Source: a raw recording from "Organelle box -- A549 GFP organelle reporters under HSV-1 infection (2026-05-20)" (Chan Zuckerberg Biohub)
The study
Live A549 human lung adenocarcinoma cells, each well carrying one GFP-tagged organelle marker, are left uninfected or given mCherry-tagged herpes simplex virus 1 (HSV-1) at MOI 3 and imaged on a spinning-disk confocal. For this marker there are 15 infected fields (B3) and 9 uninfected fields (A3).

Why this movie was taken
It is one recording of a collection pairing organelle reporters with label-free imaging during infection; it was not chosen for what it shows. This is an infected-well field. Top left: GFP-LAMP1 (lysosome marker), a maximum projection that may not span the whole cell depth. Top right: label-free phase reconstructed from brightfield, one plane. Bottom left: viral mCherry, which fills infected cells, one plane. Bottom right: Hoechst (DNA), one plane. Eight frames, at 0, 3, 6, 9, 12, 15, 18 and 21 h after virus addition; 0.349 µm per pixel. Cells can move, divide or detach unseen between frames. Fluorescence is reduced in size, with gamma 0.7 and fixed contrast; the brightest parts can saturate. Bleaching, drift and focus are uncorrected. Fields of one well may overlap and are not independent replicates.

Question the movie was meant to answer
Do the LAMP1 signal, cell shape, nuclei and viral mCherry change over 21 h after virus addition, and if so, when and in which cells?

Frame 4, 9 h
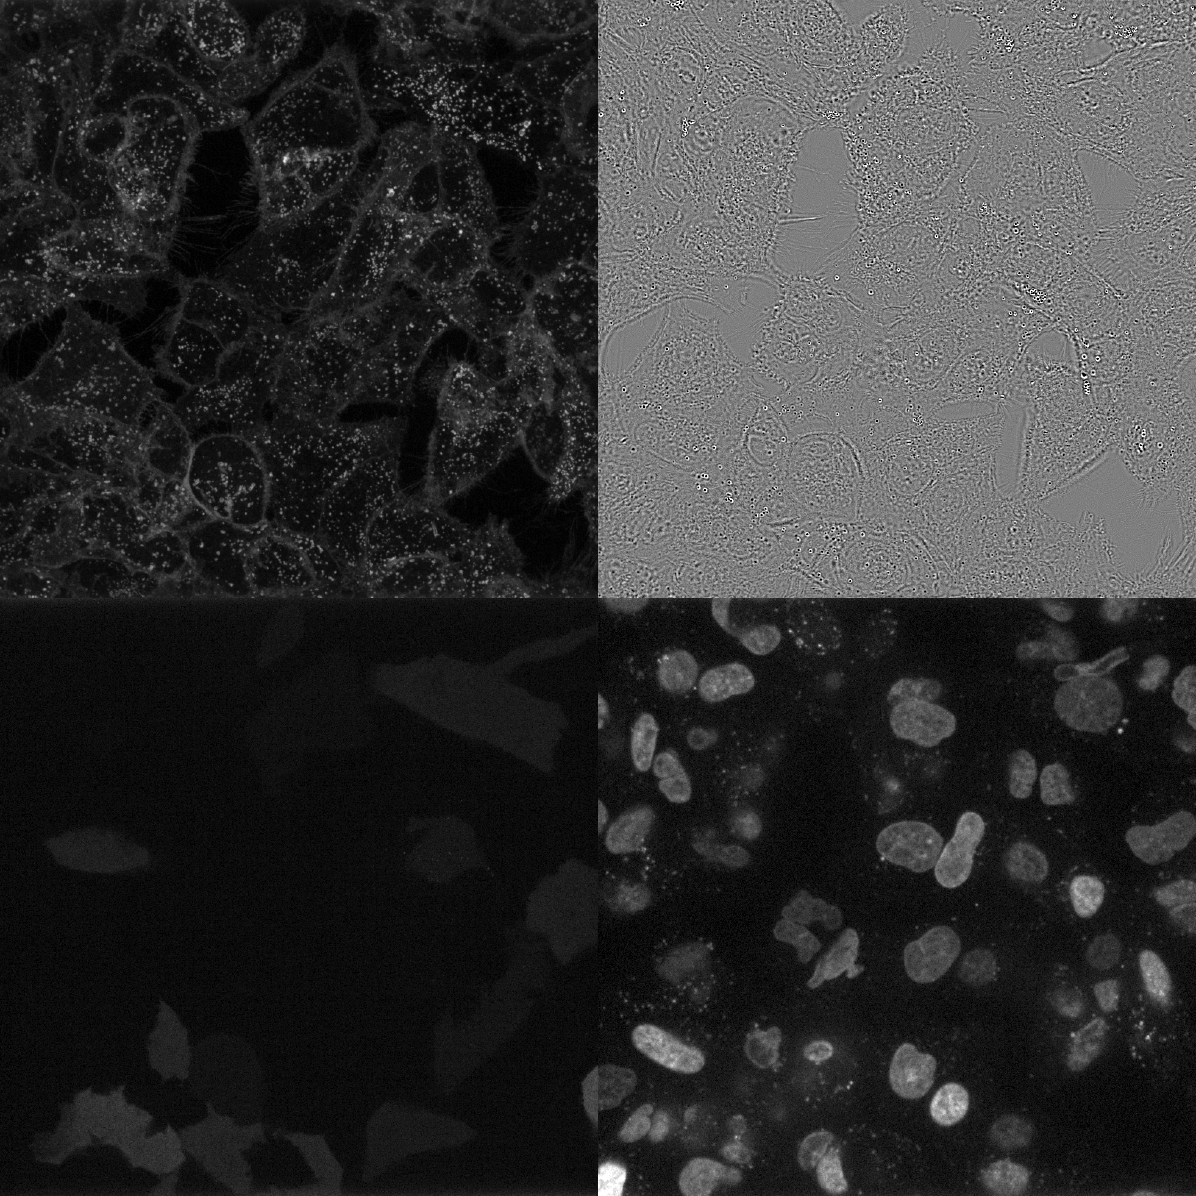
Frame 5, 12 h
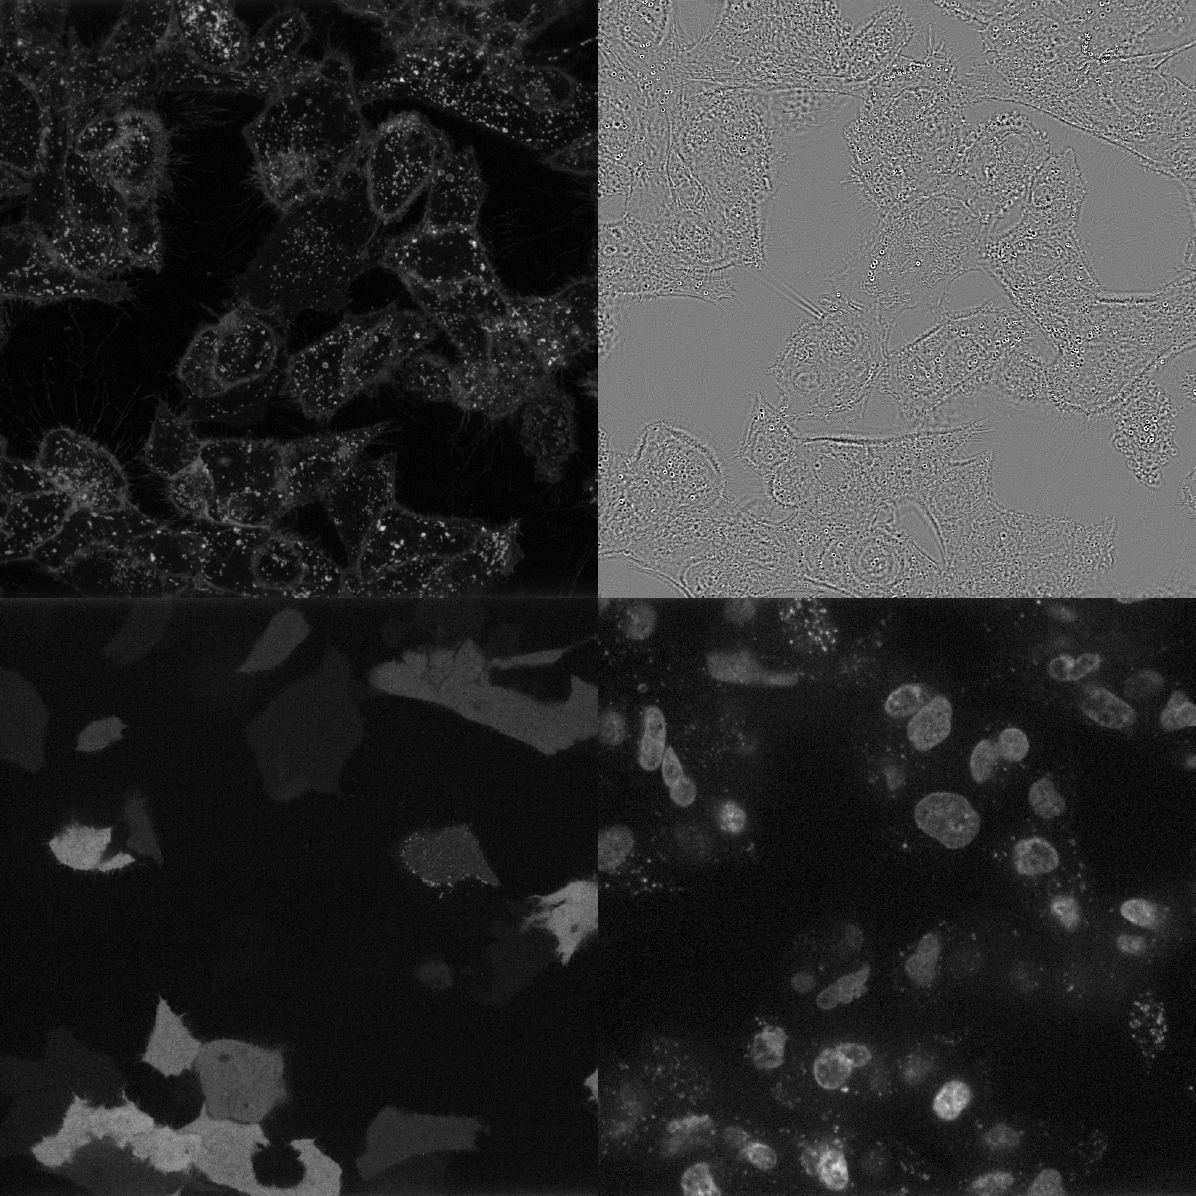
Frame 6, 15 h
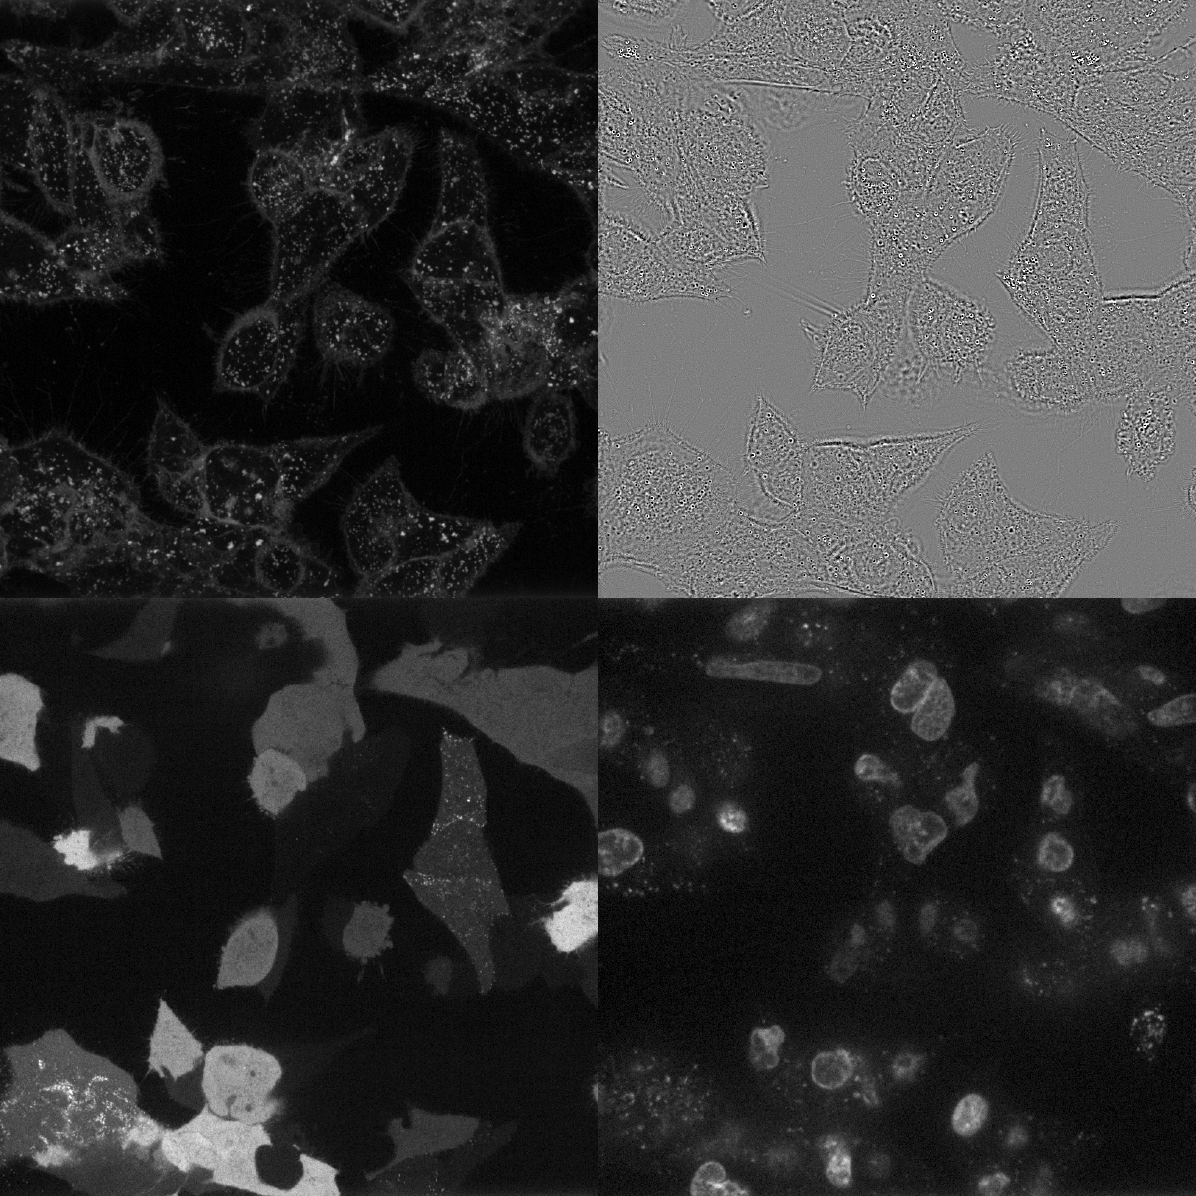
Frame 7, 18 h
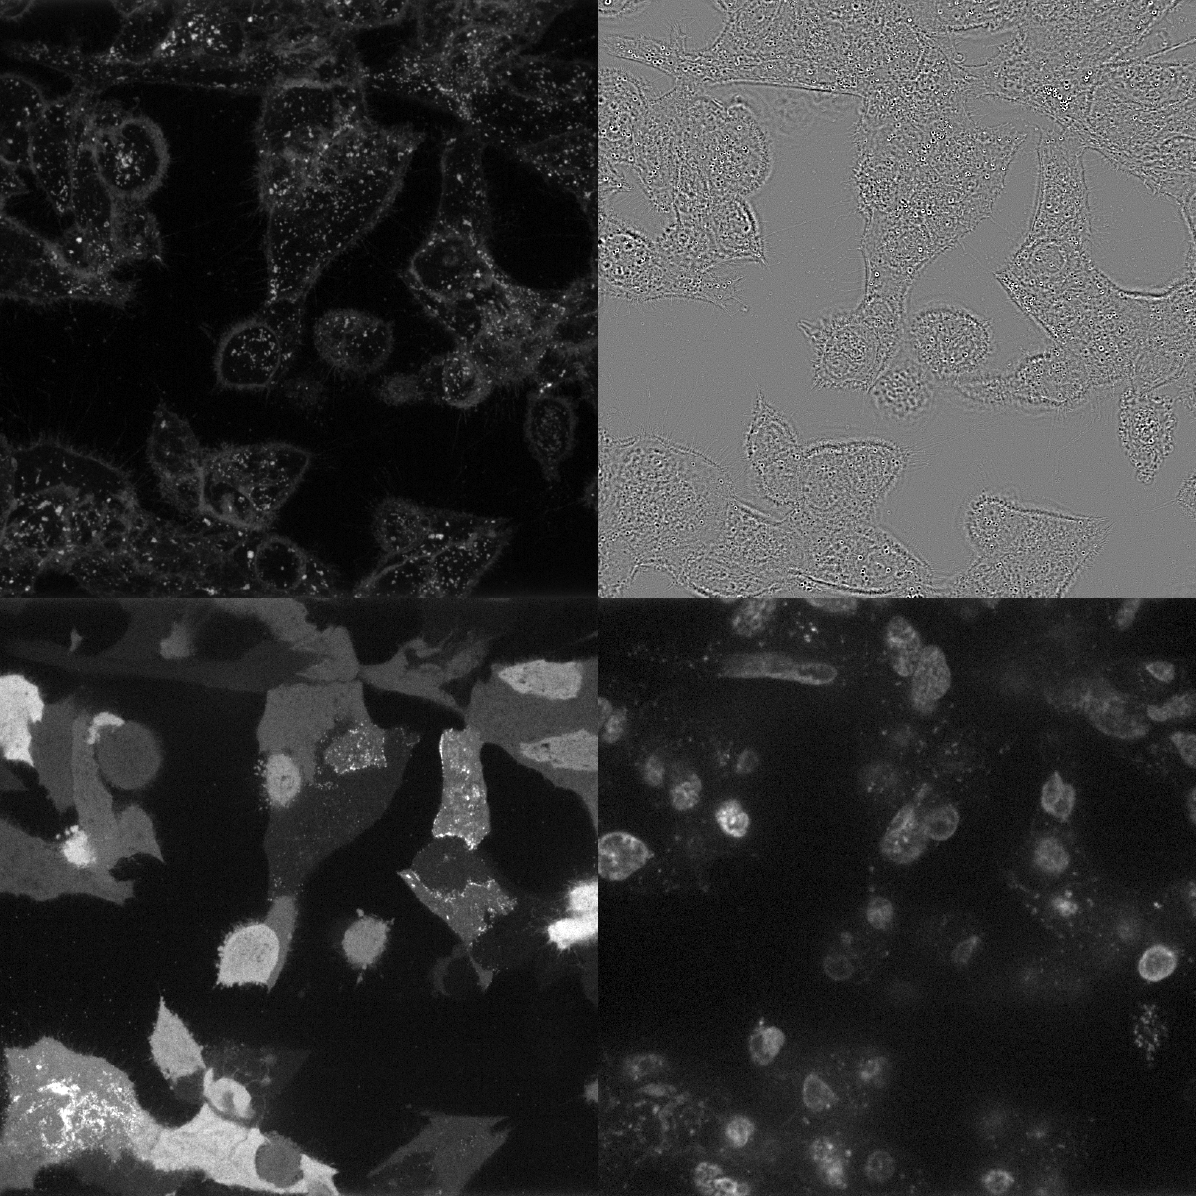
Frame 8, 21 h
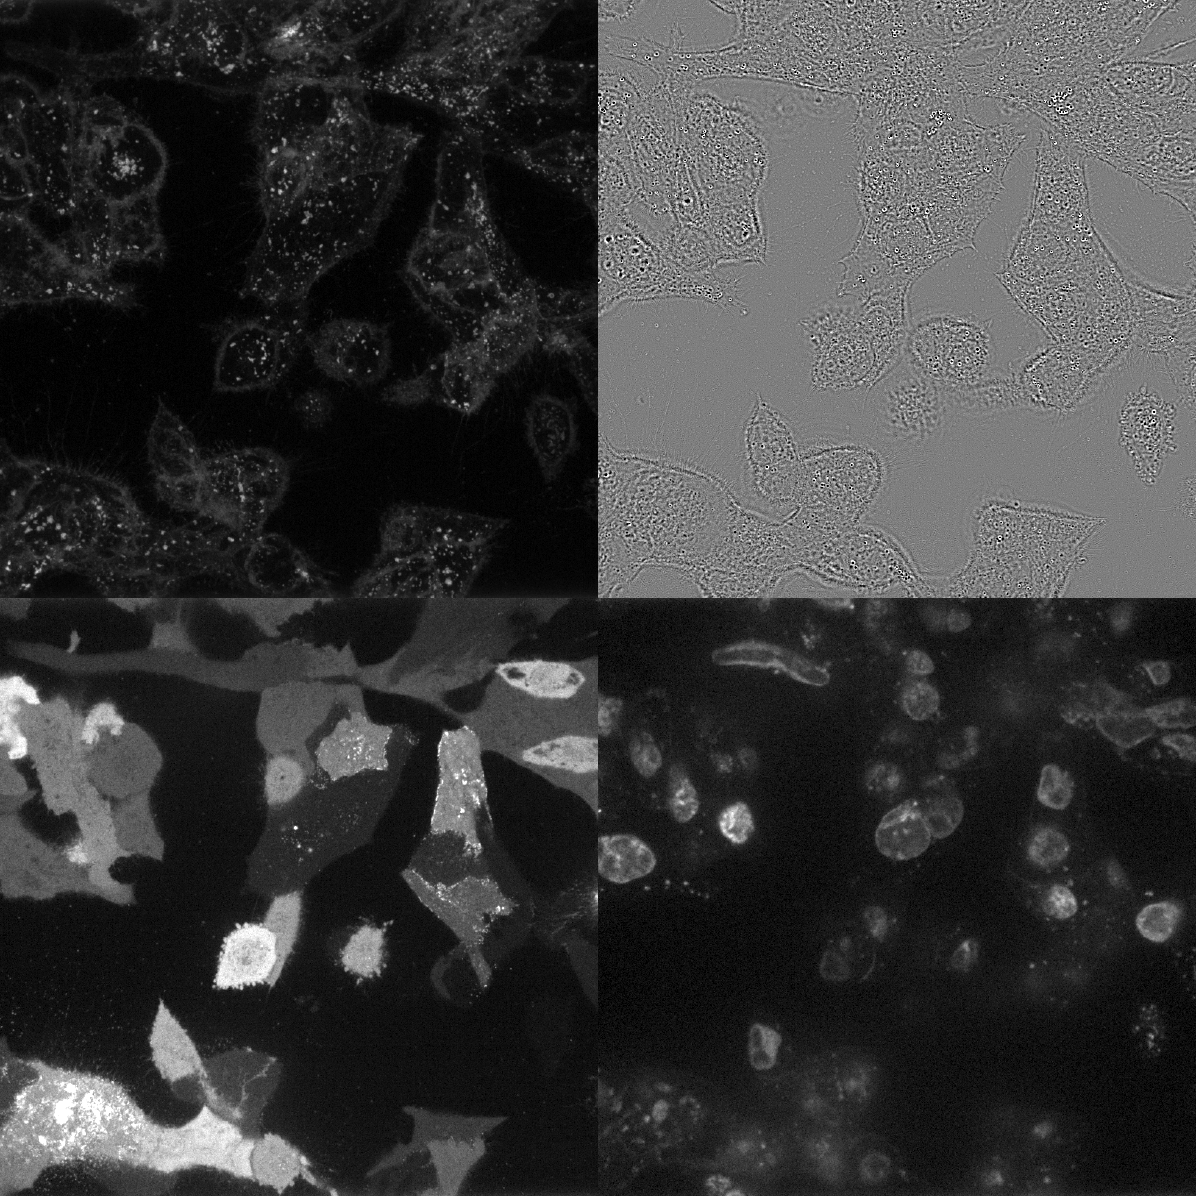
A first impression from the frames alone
MCherry specks line cell borders, and expression then rises in the two cells flanking the first positive one. Seen: one faint cell carries mCherry specks at 9 h and has them along its borders at 12 h. Its two neighbours are dark at 12 h, speckled at 15 h and brighter than it by 18 h, and one is filled with diffuse reporter by 21 h. Known: HSV-1 particles gather at cell contacts in other cell types. Inference: this order fits local spread across junctions. Late primary infection at MOI 3, or uptake of reporter-bearing debris, could look the same. Three-hour gaps and one reporter plane leave the direction of transfer unproven.

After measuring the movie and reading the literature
Virus-colour specks at cell edges, then neighbours brighten
In one group of three herpes-infected lung cells, the first cell to show the viral colour gathers bright specks along its edge and both dark neighbours light up within three hours, but most dark cells in the well were lighting up then, so the pictures do not show that the first cell infected them.

The spread claim is not established: the test it needs, whether a dark cell turns on sooner beside a positive one, was null in its strict form (11 of 32 near, 14 of 52 far, p=0.13), and no capsid label or faster frames exist here.

What is seen. In field B_3_8 one cell is faintly positive for viral mCherry at 9 h with a few specks. At 12 h the specks crowd its edge: 15 of 23 within 2.1 µm, where 29% would be expected. They lie on the left and lower sides. The upper contact has none and the side mostly facing a cell-free gap has three, so a preference for contacts is not shown at that time. At 12 h the upper neighbour is at background and the lower nearly so. By 15 h both match the first cell (95 and 98 against 87) and specks line both contacts; by 18 h both exceed it (293 and 201 against 84). The first reader's observation stands for this one trio. By eye, the full order did not recur in 3 of 3 other infected fields.

What the specks are is untested. They are near zero from 9 h in 2 of 2 uninfected fields and do not coincide with LAMP1 spots at 9-15 h. At 18 h they overlap Hoechst more than chance (z 3.5), which I cannot explain. Virus-derived particles or vesicles are the likeliest reading (about 60%, inference).

Did the first cell infect the others? In Vero cells a transferred bolus was followed by expression about 4 h later (PMC10883806), so the timing is possible. But 24 of 38 tracked nuclei dark at 12 h were on at 15 h, so two neighbours doing so has a chance near 0.4, or 0.09 to 0.18 under the stricter dark rule. Cells positive at 9 h are already clustered when pooled (p=0.0035), though clearly in only 2 of 4 fields. Specks near a dark nucleus give a hint in favour (0.80 of 10 against 0.44 of 123, p=0.08). I put local transfer at about 35% and late primary infection at about 45%.

Artefacts. mCherry is a single plane, so projection cannot make the specks, but one plane and 3 h gaps could hide an earlier onset in the neighbours. The trio was chosen by eye.

What is known. HSV-1 accumulation at contacts and transfer across them were filmed with tagged particles (PMC10883806). No paper accompanies this dataset. What remains is a plausible A549 example, and a first cell that plateaus while 2 of 2 neighbours overtake it.

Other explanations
- Late primary infection or asynchronous onset at MOI 3: about 45%. For: base rate 24 of 38 and pooled 9 h clustering. Against: does not itself explain the specks; clustering is clear in 2 of 4 fields (main p=0.005, B_3_5 p=0.043) and not in B_3_12 (p=0.51) or B_3_13 (p=0.12).
- Sister cells or shared local state: a version of the above, untested because lineage is unresolved at 3 h.
- Uptake of reporter debris or vesicles without infection: under 10% for these neighbours, whose diffuse reporter reaches 255 and 416.
- Cell fusion or cytoplasmic sharing: about 5%. For: equal levels at 15 h (87, 95, 98). Against: sharp boundaries, LAMP1-lined borders, divergence at 18-21 h.
- GFP bleed-through, autofluorescence or hot pixels: under 5% for the bulk (controls near zero from 9 h). Not excluded for individual specks.

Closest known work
Nearest, opened: PMC10883806, Bergeman 2024. HSV-1 particles accumulate at the periphery and contacts in several cell types from about 5 h; a bolus passes to an uninfected cell, which expresses capsid protein about 4 h later. Same: peripheral specks, then neighbour expression. Differs: tagged capsid and glycoprotein, frames every 60 s, mainly Vero, transfer seen directly. Left as new here: an A549 example with a reporter of unstated fusion, and a first cell that plateaus while 2 of 2 neighbours overtake it. Neither is shown to be spread.
- PMC10374626 (passages opened): HSV-1 in HeLa, infected cells and uninfected neighbours, late secondary infections inferred; fixed cells, no specks.
- PMC5676043 (passages opened): single-cell variability of HSV-1 reporter expression with cell cycle and local density; supports the asynchronous-onset rival.
- PMC7503644, PMC8704881 (openings only): reviews of sorting to junctions and cell-cell spread.
- PMC5742154, PMC5923088 (openings only): light particles and microvesicles as alternatives for the specks.

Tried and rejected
- First neighbour test: strong contact effect (onset 0.72 of 58 near, 0.27 of 75 far, p<0.001). Rejected as evidence of spread because a positive area within 8 px of a dark nucleus can be that cell's own cytoplasm; requiring a dark ring removed it. The strict test is small and cannot exclude an effect.
- Specks near a dark nucleus predicting onset: 0.80 of 10 exposed against 0.44 of 123, p=0.08; among contacting cells 0.89 of 9 against 0.58 of 69, p=0.09. A hint, underpowered.
- Contact against gap-facing edge at 12 h: no clear preference.
- LAMP1 coincidence: null at 9-15 h, weakly positive but unremarkable at 18 h; Hoechst positive at 18 h.
- Speck totals: absolute-threshold counts rise with shot noise in bright cells, and the relative detector finds similar dark-peak counts from 12 h. Neither is used as a whole-field speck number.
- Not run: speckled against smooth first cells matched for brightness; an automated count of speck-then-onset events; a second-well replicate (none exists for this marker).
- Projection and excerpting: mCherry is one plane, so it is not a projection effect, and no averaging over frames was done. LAMP1 is a maximum projection, which dilutes the coincidence test. One plane could hide reporter above or below it; the upper neighbour's nucleus is visible in the Hoechst plane at 12 h, but it is not known that the two planes are the same. Down-sizing may merge specks. The 3 h sampling could make a gradual or reversed order look like this one. The trio was picked by eye, so its own order carries no p-value.

